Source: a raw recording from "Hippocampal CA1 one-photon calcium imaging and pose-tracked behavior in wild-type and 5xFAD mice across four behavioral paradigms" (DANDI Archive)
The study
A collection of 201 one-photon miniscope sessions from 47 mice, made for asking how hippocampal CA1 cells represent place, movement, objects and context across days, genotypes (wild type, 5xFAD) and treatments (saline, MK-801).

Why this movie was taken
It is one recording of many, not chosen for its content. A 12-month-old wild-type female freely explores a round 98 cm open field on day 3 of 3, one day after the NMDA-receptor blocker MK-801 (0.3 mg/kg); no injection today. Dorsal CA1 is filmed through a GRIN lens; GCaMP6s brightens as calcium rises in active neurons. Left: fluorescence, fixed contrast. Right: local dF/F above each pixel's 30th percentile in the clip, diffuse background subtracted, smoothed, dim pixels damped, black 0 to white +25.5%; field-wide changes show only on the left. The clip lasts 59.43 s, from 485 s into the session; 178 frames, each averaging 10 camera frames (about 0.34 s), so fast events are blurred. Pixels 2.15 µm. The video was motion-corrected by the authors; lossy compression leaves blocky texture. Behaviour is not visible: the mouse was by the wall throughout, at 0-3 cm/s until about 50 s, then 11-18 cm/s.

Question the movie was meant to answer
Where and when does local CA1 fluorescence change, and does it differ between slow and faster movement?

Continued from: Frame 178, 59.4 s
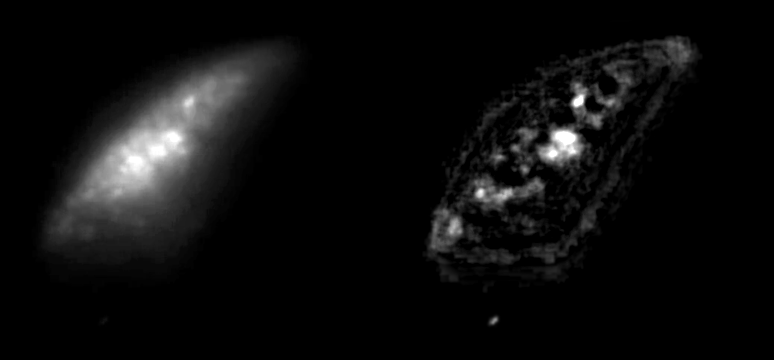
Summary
CA1 pyramidal cells fire when excitation from CA3 and entorhinal cortex overcomes local inhibition. Spike-driven calcium brightens GCaMP6s, which then fades over a second or more, outlasting the spikes. Throughout this clip a small, changing minority of cells or tight clusters was active.

While the mouse was slow, activity passed between patch-side and far groups (0-10 s), and an adjacent midway pair joined at 11.4 s. Small groups kept turning over until a two-part focus came on at 28.9-29.5 s, two far foci rose together at about 30.2 s, and the two-part focus brightened again at 31.2 s. The tightest cluster of onsets came at 34.2-34.9 s, when patch-side and dim-end cells joined within about a second; it then broke up unevenly. The brightest dim-end cell peaked at about 35.5 s and declined steadily, to half by about 44 s and a quarter by 50 s.

As the mouse sped up, the whole field brightened by about a third within three seconds. A patch-side focus led at 51.4 s, the two-part focus and its neighbour fired again by 52.4 s, and patch-side and far foci followed by 53.7 s. Midway and far activity persisted to 59.4 s.

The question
The movie answers where and when clearly, but the speed comparison only partly. Local fluorescence changed in compact foci beside the resting patch, midway, in the far group and at the dim end, mostly with staggered onsets, and both states showed this turnover. Two things differ with speed. Raw fluorescence rose from about 68 to 91 display units after 50 s and stayed there, above any slow-period value (maximum about 82). Tissue with a local rise above about 10% reached 7% by 53 s and nearly 9% by the end, against 5.5% at the slow-period peak (36.3 s) and about 1% just before speeding up. The densest burst of new onsets, however, came while slow (34.2-34.9 s), and smaller field-wide rises also occurred then (28.5-29.9, 41-44 s). So activity is broader during this faster bout, but the link to speed is not established: there is one bout of about 9 s, no position data and slow calcium decay, and residual diffuse brightening may inflate the local area.

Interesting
1. The whole field brightened with movement (50.4-53.4 s). Fine structure kept its absolute contrast, so added diffuse light is likelier than defocus. A saline-treated mouse of the same study brightened too, from about 70 to 106 units, starting shortly before its walking peaked, so the effect need not depend on MK-801 and may follow arousal. Neuropil and interneurons, many of which in CA1 increase activity with running speed [PMC10808551], could contribute; stray light and blood absorption remain possible. Confidence is high for the rise, low for its cause. Test with a calcium-independent channel and many movement onsets.

2. Separated cells joined within about a second at 34.2-34.9 s, after the two-part focus and far cells. This could be a ripple series or shared CA3 volley; single ripples last under a tenth of a second in awake mice [PMC5263253]. Confidence is moderate for clustered onsets, low for ripples. Test with unaveraged frames, shuffled onset times and simultaneous local field recordings.

3. Several sites fired repeatedly: one patch-side site at about 2.5 and 23 s, the outermost far site at 4 and 30 s, and, within about 10 µm, a patch-side, a far and a dimmer-side site both while slow and while moving faster. The same cells may serve both states, as replay would require, but blur could merge neighbours. Confidence is moderate for the slow-period repeats, low for identity across states. Test by source extraction across the whole session, comparing activity order between states, or two-photon imaging.

